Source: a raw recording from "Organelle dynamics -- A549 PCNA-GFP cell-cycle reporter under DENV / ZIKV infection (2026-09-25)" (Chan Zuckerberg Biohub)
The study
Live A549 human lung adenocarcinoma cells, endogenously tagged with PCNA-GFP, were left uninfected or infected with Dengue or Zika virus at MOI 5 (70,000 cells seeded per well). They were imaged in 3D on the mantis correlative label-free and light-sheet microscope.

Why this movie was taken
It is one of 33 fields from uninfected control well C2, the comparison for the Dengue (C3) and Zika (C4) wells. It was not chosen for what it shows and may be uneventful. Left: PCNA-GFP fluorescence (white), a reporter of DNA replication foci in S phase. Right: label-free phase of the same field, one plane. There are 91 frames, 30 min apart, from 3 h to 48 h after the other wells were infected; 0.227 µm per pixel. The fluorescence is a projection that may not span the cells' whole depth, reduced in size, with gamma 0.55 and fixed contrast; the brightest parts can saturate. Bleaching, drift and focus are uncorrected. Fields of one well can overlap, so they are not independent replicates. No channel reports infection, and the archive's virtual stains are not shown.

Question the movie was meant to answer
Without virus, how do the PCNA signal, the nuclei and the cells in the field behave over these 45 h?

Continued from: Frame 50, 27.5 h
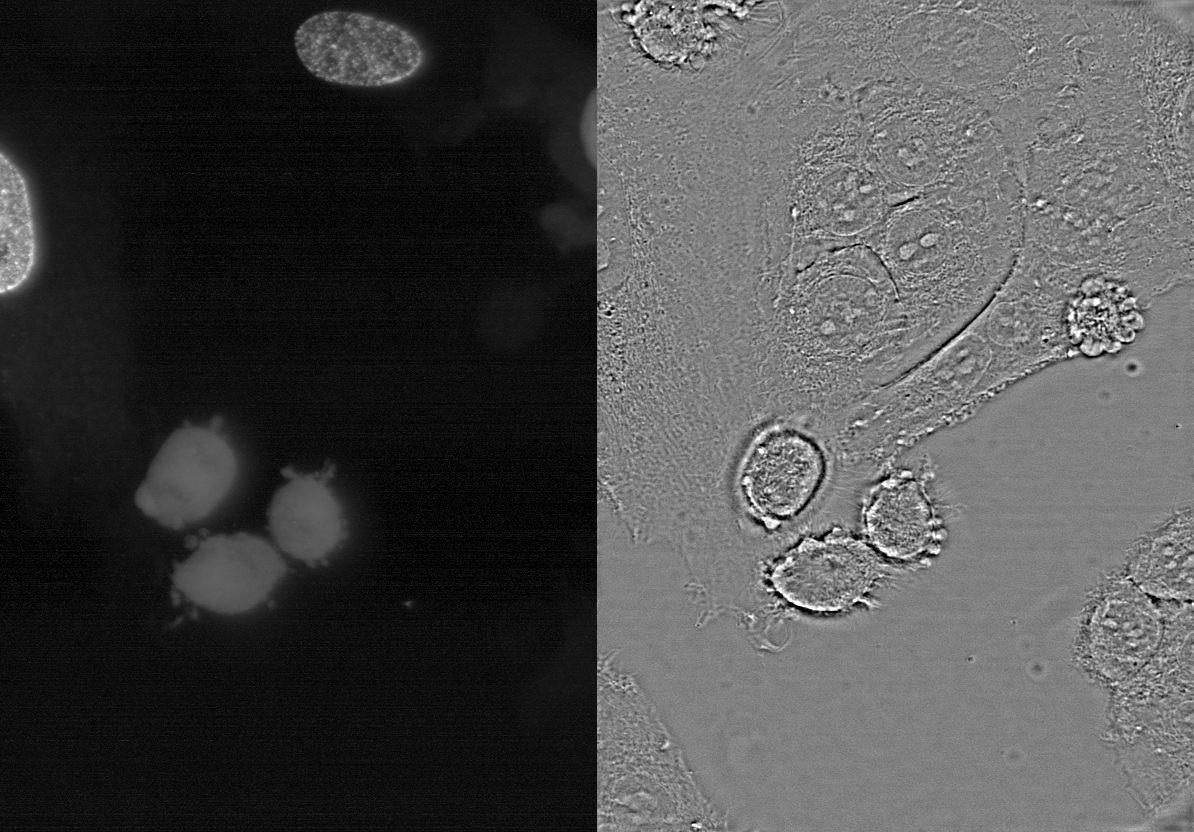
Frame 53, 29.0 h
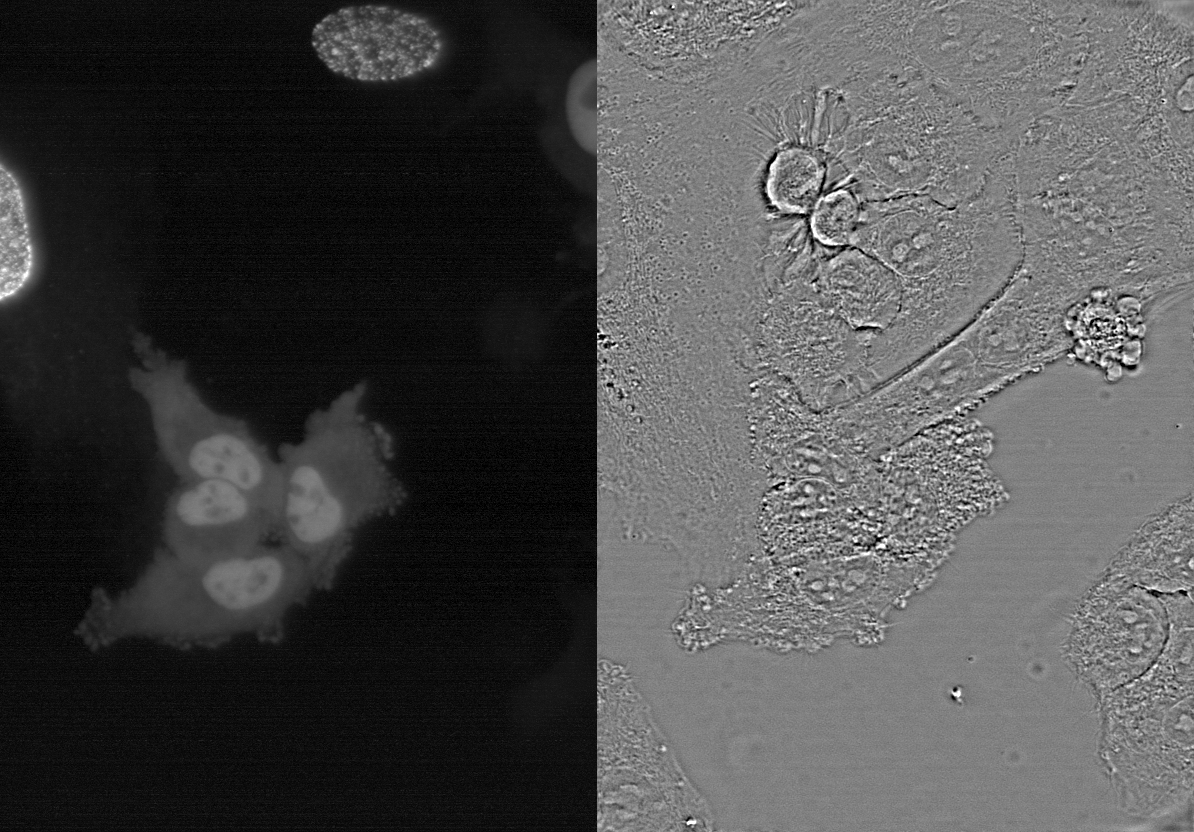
The four granddaughters of the original bright cell are now in early G1. The last rounded sister cleaved between 27.5 and 28.0 h, so its cycle took about 24 h, close to its sister's 23.5 h. By 28.0 h all four cells already had small nuclei enriched in PCNA, presumably through import across rebuilt envelopes. By 29.0 h those nuclei have grown, with clear nucleolar gaps and no replication foci, while a cytoplasmic pool remains. As the cells flattened, their total PCNA signal returned to its level before mitosis, so the clamp survived division. The cells respread with blebbed leading margins.

Two adjacent cells in the upper group have also entered mitosis, without detectable PCNA-GFP. One rounded by 28.5 h and has since flattened, probably into two daughters. The other was still contracting at 28.5 h and is now two small spheres held by retraction fibres. The rough cell at the field edge reflattened by 28.0 h, favouring mitosis over death.

The elongated cell's PCNA foci stand out more sharply after 13 h or so in S phase, without the large late-S clusters yet. The incoming cell's nucleus, still partly outside the field, stays smooth.

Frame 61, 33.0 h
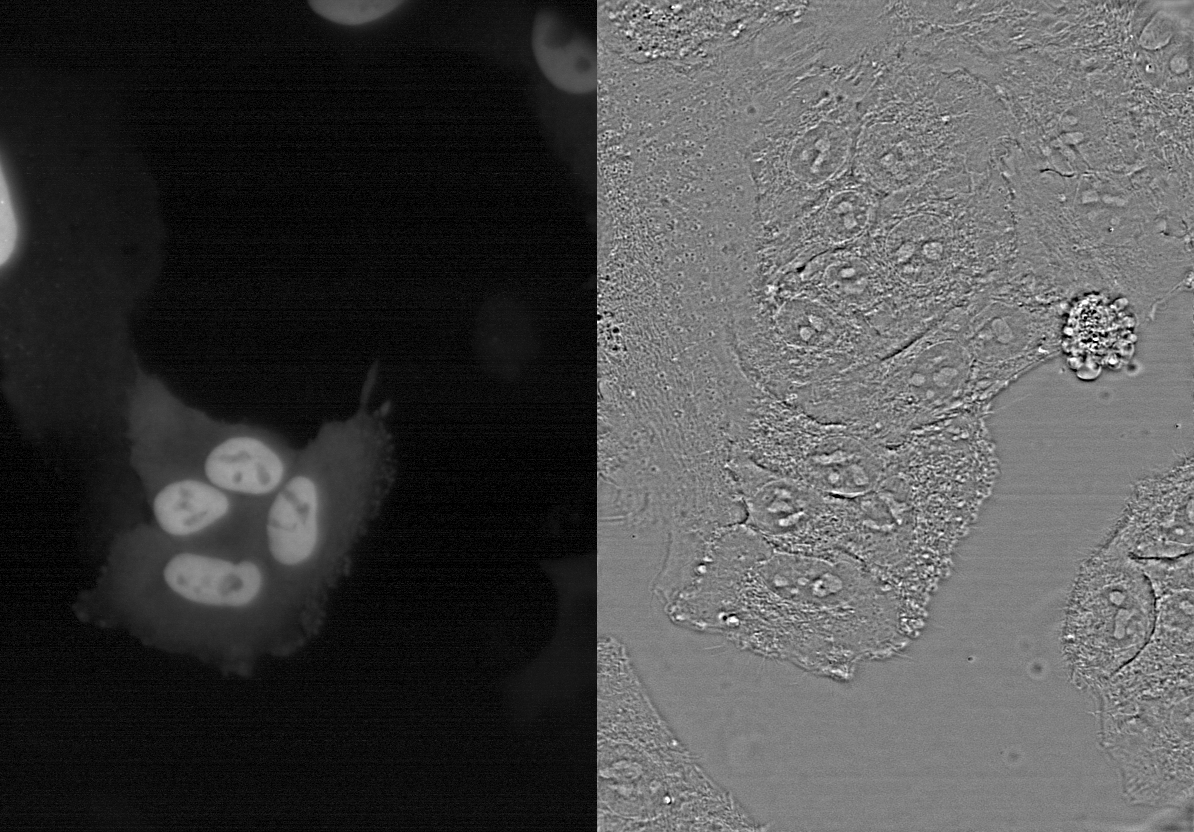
The elongated cell and the large edge neighbour have both finished S phase and probably entered G2. In the elongated cell, PCNA gathered from many fine foci into fewer, larger, brighter clusters by 30.5–31.0 h, the late-S pattern missing until now. Only scattered spots remained at 31.5 h, and PCNA was smooth by 32.0 h, presumably because the last clamps had unloaded. Its S phase thus lasted about 16 h, close to the sisters' 14.5–15.5 h, so the large difference between them lay before S phase. The neighbour coarsened similarly and was nearly smooth by 32.5 h, though its nucleus is only partly in view.

The four granddaughters remain in G1. Their nuclei have enlarged and concentrated PCNA around crisp nucleolar gaps, without foci. At 5 h or more after cleavage, they have already passed their mothers' 4.5 h G1. Their spreading margins bleb less.

The incoming cell's nucleus has moved further into view, smooth around large nucleolar gaps since 27.0 h. That excludes active S phase but not G1, G2 or arrest.

In the upper group, the paired spheres had flattened by 29.5 h, confirming completed mitosis.

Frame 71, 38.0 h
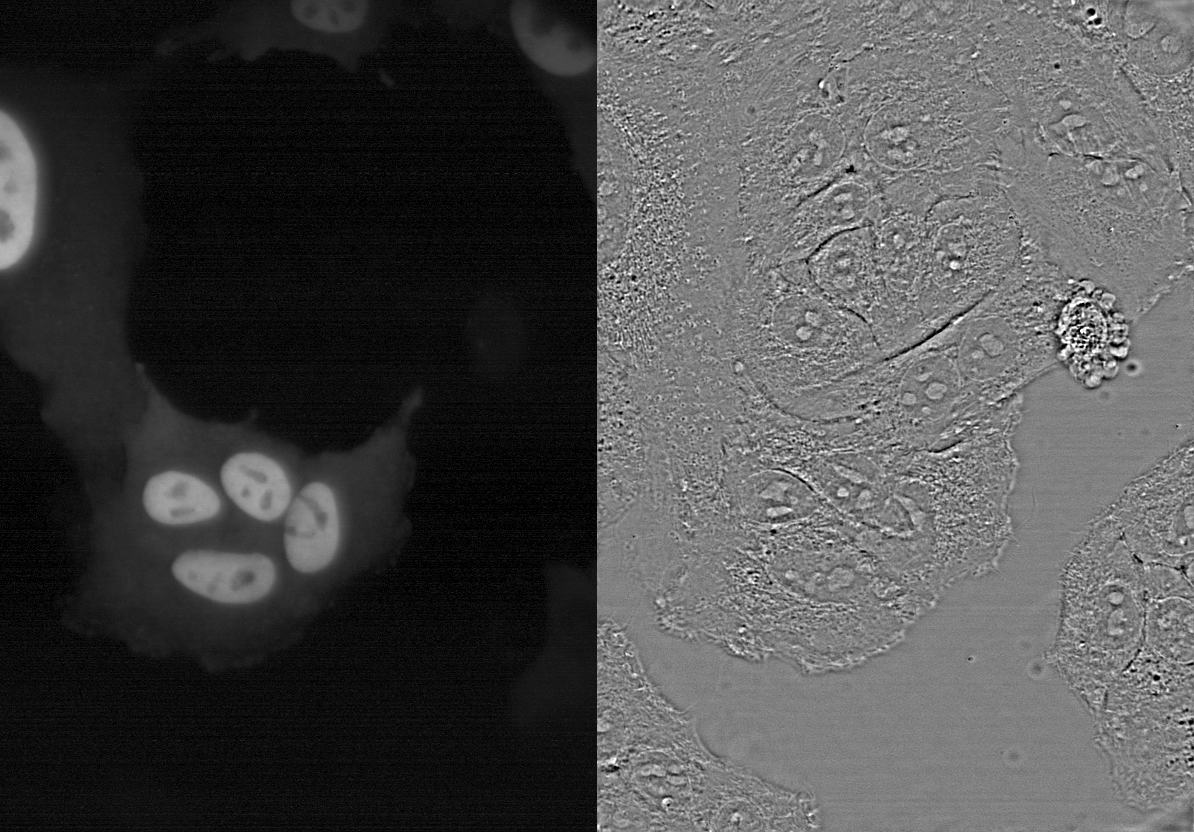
The four granddaughters are still in G1, or in a G0-like pause, 10 h after cleavage and more than twice as long as their mothers' 4.5 h G1. Their PCNA stays smooth around crisp nucleolar gaps, so no bulk origin firing is evident. Crowding might delay entry, but this field cannot test that.

The PCNA-positive cell at the upper edge, probably the elongated cell, has probably divided. Its nucleus left view by 34.5 h, retraction fibres marked the site at 35.5 h, and by 36.0 h a blebby, respreading cell held diffuse PCNA. By 36.5 h it had a faint nucleus, which brightens by 38.0 h, presumably by import; only one daughter is in view. If identity holds, G2 lasted about 3.5 h. The large edge neighbour remains smooth and undivided after over 5 h of probable G2. The incoming cell's nucleus also stays smooth, but its PCNA is fading while the granddaughters' holds steady, which argues against bleaching alone.

In the upper group, a cell without detectable PCNA-GFP was flat at 35.5 h, two spheres by 36.5 h, and two flattened daughters by 38.0 h. A cell at the lower edge rounded at 36.0 h and was flat by 36.5 h, probably another division. The group below advances into the open gap as the granddaughters' blebbing fades.

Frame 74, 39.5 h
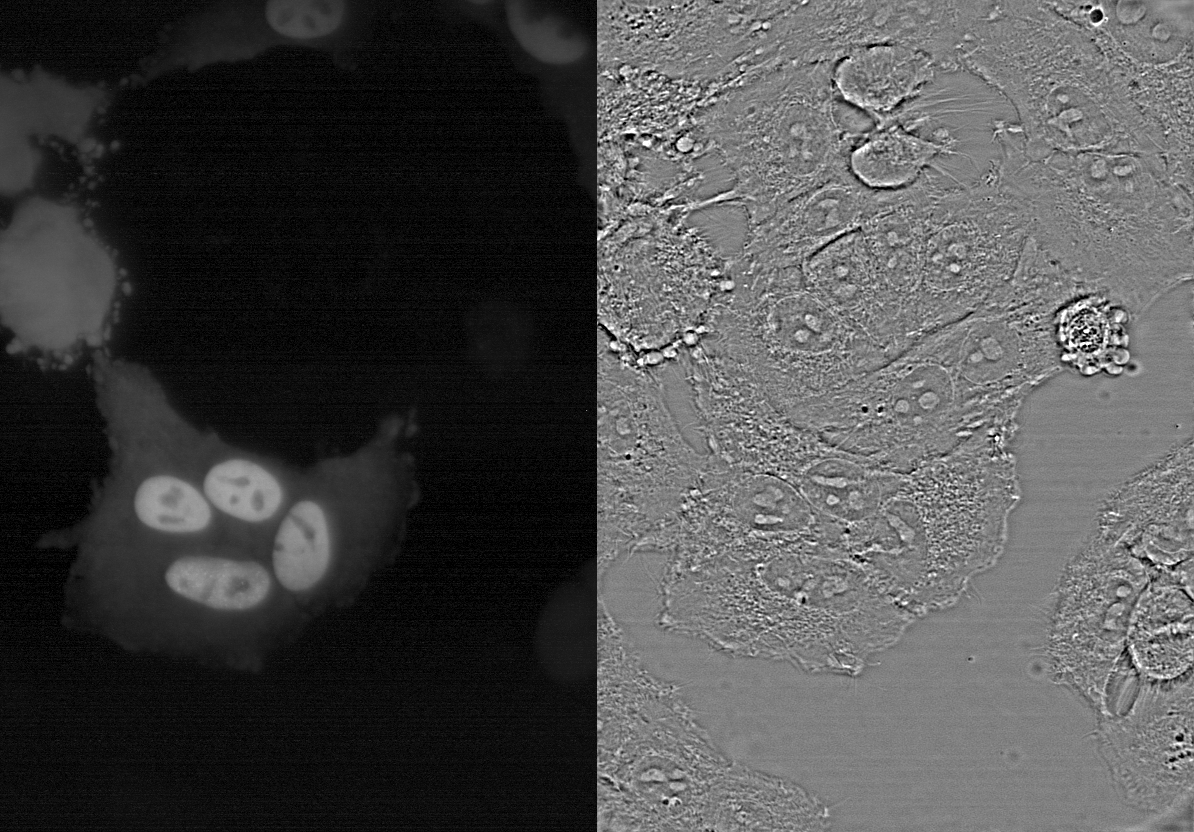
The large edge neighbour has ended its G2 and divided. Its nucleus was intact at 38.0 h, but by 38.5 h the envelope had broken down and PCNA filled a still-spread cell, so release preceded most of the rounding. By 39.0 h the cell had contracted, leaving a fringe of retraction fibres, and a thin bar lacking PCNA crossed it: almost certainly the metaphase plate, with condensed chromosomes excluding unbound clamp. By 39.5 h two blebbing daughters lie on either side of that plane, with no re-formed nuclei evident. G2 thus lasted about 6 h, longer than the sisters' 4 h or so.

An upper-group cell without detectable PCNA-GFP rounded by 39.0 h and cleaved by 39.5 h. At the opposite edge, a faintly PCNA-positive cell has rounded, probably entering mitosis.

The lowest granddaughter nucleus has turned mottled while its three relatives stay smooth, possibly early S phase about 12 h after cleavage; a single frame leaves this tentative.

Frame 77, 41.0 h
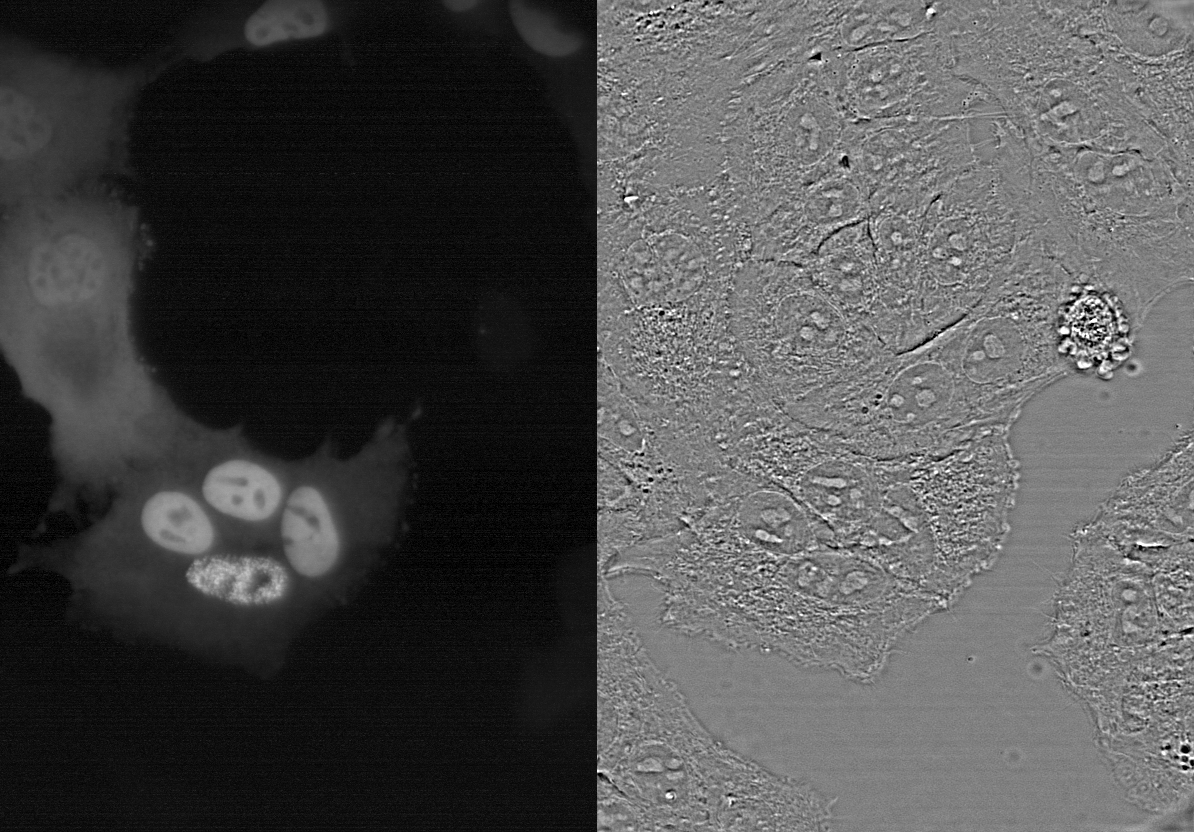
The lowest granddaughter has entered S phase, confirming the tentative reading at 39.5 h. By 40.0 h its PCNA had gathered into dense, bright foci with a dimmer background between them, presumably as clamps moved from the free pool onto newly fired origins. The foci persist to 41.0 h. Its three relatives stay smooth with crisp nucleolar gaps, ruling out a general focus change. Its G1 lasted about 12 h, against its mother's 4.5 h. The mothers entered S together, but this cell's own sister has not yet followed, so shared birth does not guarantee shared timing.

The edge neighbour's daughters respread rapidly, and the lower one has reached the granddaughters' group. Its nucleus was barely visible at 40.0 h; by 41.0 h it is slightly enriched in PCNA around many small gaps, probably nucleoli re-forming before they fuse. Most PCNA remains cytoplasmic, so import is still incomplete.

The upper-group pair had flattened by 40.0 h. The rounded cell at the opposite edge appeared as two faintly PCNA-positive bodies by then, supporting division.

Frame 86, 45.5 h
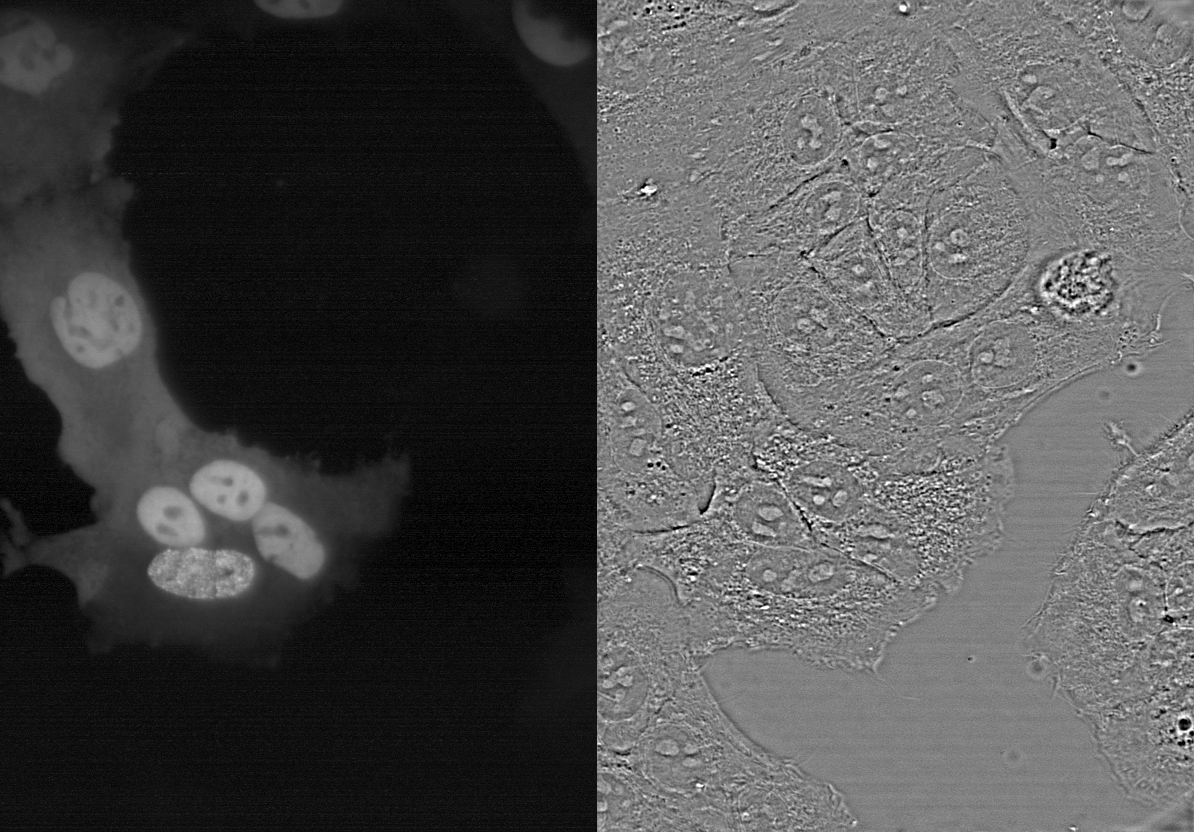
The lowest granddaughter is still replicating about 6 h after S-phase onset. Its nucleus has enlarged, and its coarse PCNA foci have become a finer, denser grain, much as in its mother's generation, probably as early replicons finish and new origins fire. Its three relatives remain smooth with sharp nucleolar gaps 17.5 h after cleavage, so they are in a long G1 or a G0-like pause.

The edge neighbour's lower daughter has continued rebuilding its nucleus. PCNA rises there steadily as the nucleus grows, and the many small gaps give way to fewer, irregular ones, consistent with nucleoli fusing. The cytoplasm still holds much PCNA 6 h after cleavage, so import or retention seems slower than in the granddaughters. Its probable sister's nucleus also shows more clearly by 45.5 h.

The blebbed cell has lost its outer blebs and compacted by 45.0–45.5 h, while a neighbour's lamella spreads past it. The granddaughters' group has met the sheet below, narrowing the open gap. No new mitotic rounding is evident.

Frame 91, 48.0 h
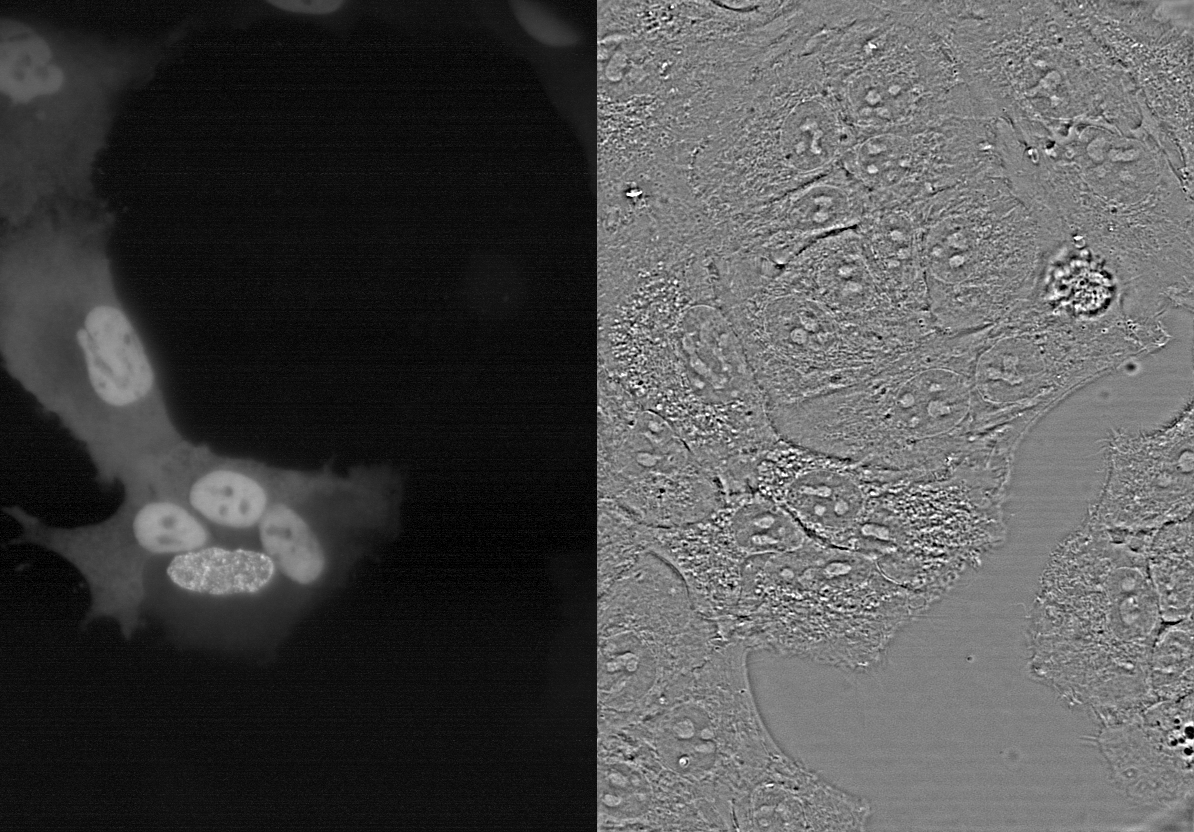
The lowest granddaughter is still replicating about 8.5 h after S-phase onset. Its PCNA stays densely granular, while its nucleolar gaps fill in and the foci look somewhat coarser by 48.0 h, without the large late-S clusters. Its mother and aunt needed 14.5–15.5 h, so it is probably in mid-S. Its three relatives remain smooth 20 h after cleavage, with undiminished nuclear PCNA. The movie ends before showing whether they are slow or have left the cycle.

The incoming cell beyond the blebbed cell has also stayed smooth and undivided since its nucleus appeared at 27.0 h, 21 h in all, and its PCNA is now less than about half its early level. No S phase like those timed here fits in that span, so a long G1 or cell-cycle exit is likely.

The edge neighbour's daughter has narrowed, and its nucleus has become elongated and drawn toward the granddaughters, probably under cytoskeletal tension. A cleft and lengthwise grooves lack PCNA, so some gaps I attributed to fusing nucleoli may be envelope folds.

The lower sheet advances into the gap, while the blebbed cell never recovers. No new mitosis is evident. Over 45 h several followed cells thus cycled without virus, with three S phases of 14.5–16 h and G1 varying widely.

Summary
PCNA tracks the cycle of these A549 cells: it is smooth in the nucleus in G1 and G2, gathers into foci as clamps load at replication sites, and spreads through the cell when the envelope breaks down. The bright cell divided by 4.0–4.5 h. Its daughters entered S phase within half an hour of each other, at about 8.5–9 h, developed large late-S foci at 22 h, became smooth at 23.5–24 h, and divided at 27.5–28 h, so their cycles lasted about 24 h.

The elongated cell waited at least 12 h before starting S phase at 16 h. It finished by 32 h and probably divided by 36 h. The edge neighbour divided at 39.5 h.

Of the four granddaughters, one entered S phase at 39.5–40 h and was still replicating at 48 h; three stayed smooth for 20 h. Another PCNA-positive cell, which spread in from the edge, stayed smooth from 27 to 48 h while its PCNA faded. Cells lacking detectable PCNA-GFP also divided repeatedly, and the upper and lower sheets spread into the gap. One blebbed cell, probably dying or dead from the start, never recovered.

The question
The movie answers this partly. Without virus, cells cycled, divided and spread, and no followed PCNA-positive cell visibly died. Nuclei passed from fine foci to large clusters to smooth PCNA, as seen at 20.0 h, 22.0–22.5 h and 26.5 h. Mitosis dispersed PCNA reversibly (27.5 h, 39.5 h): total signal dipped in the round cells and returned as they flattened, so a sudden fall in nuclear signal in a virus well is not by itself damage. Smooth nuclei could persist for 20 h (48.0 h), so lack of foci is not by itself a viral effect either.

Only three S phases were timed from start to finish, two of them in sisters. One field cannot give rates for the well or test infection, and with bleaching uncorrected, slow changes in PCNA amount can only be compared between cells.

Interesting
1. S phase took 14.5–16 h, and two cells in another field of this well took about 13 and 15 h, against means of 7.6–10.1 h in three other human lines (PMC6423720). Tagged PCNA, light exposure or replication stress might slow forks, or this may be normal here. The durations are fairly secure, the cause unknown. Pulse untagged, unimaged cells with EdU then BrdU, and vary the light dose.

2. The mothers entered S phase together after 4.5 h, yet only one granddaughter entered, after about 12 h. Inherited replication damage, acting through p53 and p21, could hold the others in a G0-like state. In other A549 cultures about a fifth of cells leave mitosis with low CDK2 activity, a p21-dependent state (PMC11876327). Crowding is an alternative. PCNA is lowest in G0/G1 there, so the fading incoming cell fits cycle exit better than the three granddaughters, whose PCNA held steady. The divergence is clear, its cause a guess. Follow CDK2 and p21 reporters at different densities, then stain for 53BP1.

3. Many dividing cells lacked detectable PCNA-GFP. They need PCNA to replicate, so they probably carry untagged alleles, although weak expression or projection depth could contribute. I am confident the reporter misses divisions, less so why. Stain for total PCNA and GFP, then sort and genotype the GFP-negative cells.

